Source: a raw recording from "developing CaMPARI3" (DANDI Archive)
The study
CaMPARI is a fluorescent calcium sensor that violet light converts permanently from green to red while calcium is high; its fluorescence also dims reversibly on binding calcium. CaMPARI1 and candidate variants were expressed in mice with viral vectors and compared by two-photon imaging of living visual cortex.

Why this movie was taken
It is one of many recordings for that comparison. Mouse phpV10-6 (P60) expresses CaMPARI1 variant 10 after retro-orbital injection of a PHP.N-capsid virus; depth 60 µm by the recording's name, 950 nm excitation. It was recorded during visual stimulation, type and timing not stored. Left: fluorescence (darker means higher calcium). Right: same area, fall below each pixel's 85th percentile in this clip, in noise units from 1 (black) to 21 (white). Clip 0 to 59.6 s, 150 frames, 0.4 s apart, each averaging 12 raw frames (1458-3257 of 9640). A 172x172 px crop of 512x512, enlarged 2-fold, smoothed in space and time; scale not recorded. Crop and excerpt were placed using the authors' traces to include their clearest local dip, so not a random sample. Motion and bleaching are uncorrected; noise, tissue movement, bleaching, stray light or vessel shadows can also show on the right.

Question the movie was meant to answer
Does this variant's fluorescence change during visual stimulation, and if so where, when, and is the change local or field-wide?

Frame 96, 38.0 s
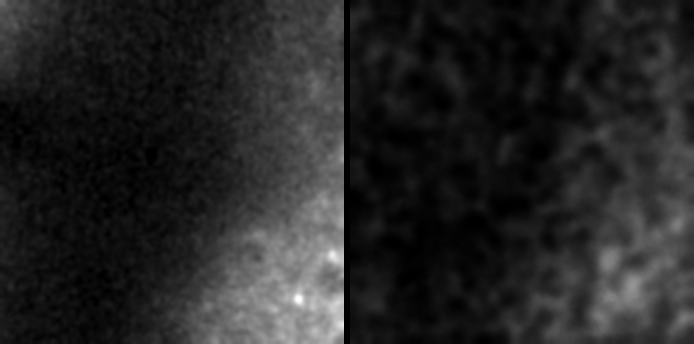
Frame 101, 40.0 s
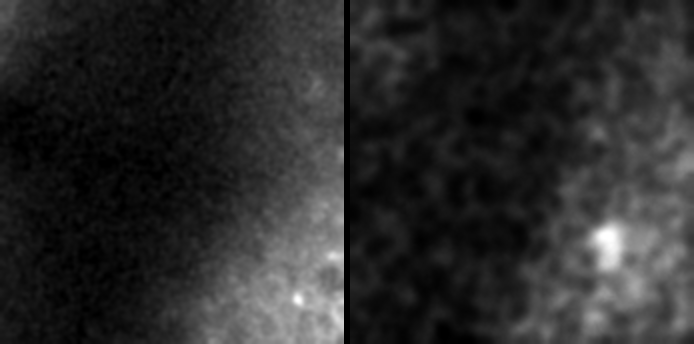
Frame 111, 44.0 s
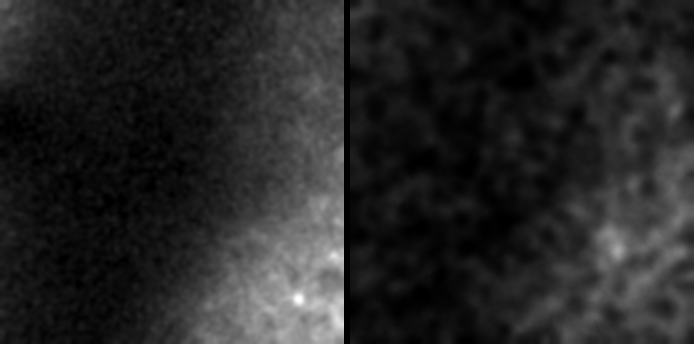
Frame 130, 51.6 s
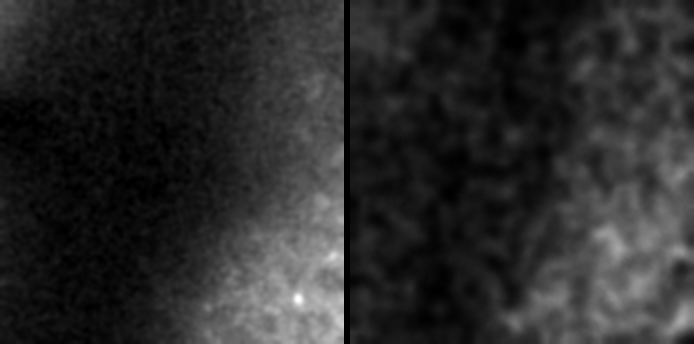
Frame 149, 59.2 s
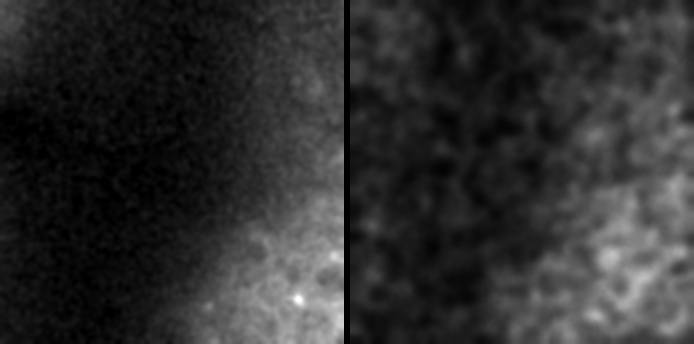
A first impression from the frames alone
One cell-sized site dims and recovers twice, about 14 s apart. The dip map shows a compact patch at 40.0 to 40.8 s and again at 54.4 s at the same ring. It has largely faded by 44.0 to 45.6 s and by 57.6 s. Per the notes, the second dip forms while the surrounding neuropil stays within about 1%, so it does not depend on the field-wide fall. CaMPARI dims on binding calcium, so repeated calcium entry into one neuron is the best reading. Repeated local movement is not excluded. The excerpt was chosen for its clearest dip, so this says little about how common such events are.

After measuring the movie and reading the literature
One cortical cell dims twice, as sensor predicts
In one recording from a living mouse's visual cortex, one ring-shaped cell briefly darkened and recovered twice about 14 seconds apart, as expected if calcium rose in it, although a depth movement of that one cell could not be tested.

What could not be tested comes first: there is no depth record, no calcium-insensitive control and no stimulus timing. Dimming is seen; calcium is inferred.

CaMPARI loses green fluorescence when it binds calcium. One ring-shaped cell beside a dark margin, probably a vessel, dims twice in this minute. Relative to its surroundings it falls 9% at 40.8 s and 8% at 54.8 s, each for about 2 s, then returns. Five choices of surround keep both dips, at 6-9%. No other place in the scanned neuropil falls more than 3.6%, nor do any of 49 matched patches fall below 0.968, where the cell reaches 0.899 and 0.928. Both events fill the same outline, about 19 raw pixels. With the 300 µm field of a similar published set-up that would be about 11 µm; this recording's scale is not stored.

The first dip coincides with a 12% fall of the bright neuropil; during the second the surround falls only 1-2%. The local event therefore does not need the field-wide one.

Movement is the serious rival. Lateral displacement equal to or larger than at the dips occurs in many frames without any dip: 36 frames, lowest ratio 0.980. The ring loses more contrast at both events than any of 54 other patches. Against this, the immediate surround also loses some contrast, the bright spot darkens a little in absolute terms, and 24-29% of the local change can be fitted as shift or defocus. A depth shift limited to this cell remains possible, at about 8%.

Averaging and smoothing could not make two cell-shaped dips: 12 raw frames (0.4 s) are averaged, with 0.4 s smoothing, and the left panel shows them without clipping or splices. They do blur the time course, so true widths may be shorter. The excerpt was selected for its clearest dip, which explains why one is here but says nothing about how common they are. The second was not necessarily selected for.

Four of five other movies have a strong site with at least two 8% dips; the fifth has none. I saw the cell in the frames in two of them, and in one of those random patches also dip often, so support from repetition is moderate.

Nearest known work, PMC9871923, reports negative single-neuron responses with CaMPARI1 in mouse visual cortex, median -0.105. What is left as new is only this variant and delivery, in one cell. No CaMPARI3 paper was found. Verdict: real, most likely calcium in one cell body, and ordinary; a stimulus link is not shown.

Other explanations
(1) Depth displacement of this cell or its edge: about 8%. For: small shared contrast loss, slow drift, 24-29% of local variance fits shift/defocus. Against: larger lateral shifts without dips, no comparable contrast loss in 54 patches, same cell-shaped pattern twice. Not excluded, because depth was not recorded. (2) Calcium in a non-neuronal cell: about 3%; promoter and cell type are not stored. (3) Shadow or vessel change: about 1-2%; three margin patches beside the cell are 0.891-0.907 at the first dip against 0.898-0.906 between, and 0.884-0.897 at the second against 0.875-0.900 just before, so no local step. (4) Noise, splice, clipping, display: below 1%; left panel at the site stays within grey levels 53-183, no repeated or jumping frames. The dip map does saturate there (frames 101-104, 138-139), so amplitudes were taken from the left panel. (5) Field-wide fall or bleaching as the whole cause: rejected; it contributes to absolute darkening at the first dip only.

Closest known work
Nearest: PMC9871923 (opened in passages), CaMPARI1 vs CaMPARI2 in mouse V1, 950 nm, 30 Hz, 512x512. States that CaMPARI dims as calcium rises; Figure 4A caption describes example single-neuron traces; median peak visual response -0.105 for CaMPARI1. Same: sensor family, region, excitation, sign, size of about 10%. Differs: local AAV injection, original CaMPARI1, known gratings (4 s on, 4 or 8 s gray). Left as new: only that variant 10 delivered by PHP.N shows it in one cell here. PMC6202339 (opened in passages): Fig. 4b caption, single-cell fluorescence changes with CaMPARI2 in V1; different sensor version and delivery. PMC9899252 (not opened, abstract): systemic PHP.eB delivery of calcium indicators; CaMPARI is not mentioned in the part shown.

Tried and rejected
Cannot be run: z registration, calcium-insensitive control, stimulus alignment, neuropil subtraction on all 9640 raw frames. Run: registration, shift/defocus regression, displacement-matched frames, local-surround motion, margin patches, contrast ranking, five annuli, random patches, clipping and splice check. Stimulus guess of 8 s (9640 frames at 30 Hz is 321 s, near 40 x 8 s): troughs fall at 1.2 s and 7.4 s of the cycle and no 8 s peak was seen in the main movie's field brightness, so a stimulus link is not supported. One earlier explanation of mine was wrong: random-patch dips in 15978716 are not mainly due to the bright site lying in the annulus, since 9 of 10 such patches lie 77 px or more away; their cause was not tested.

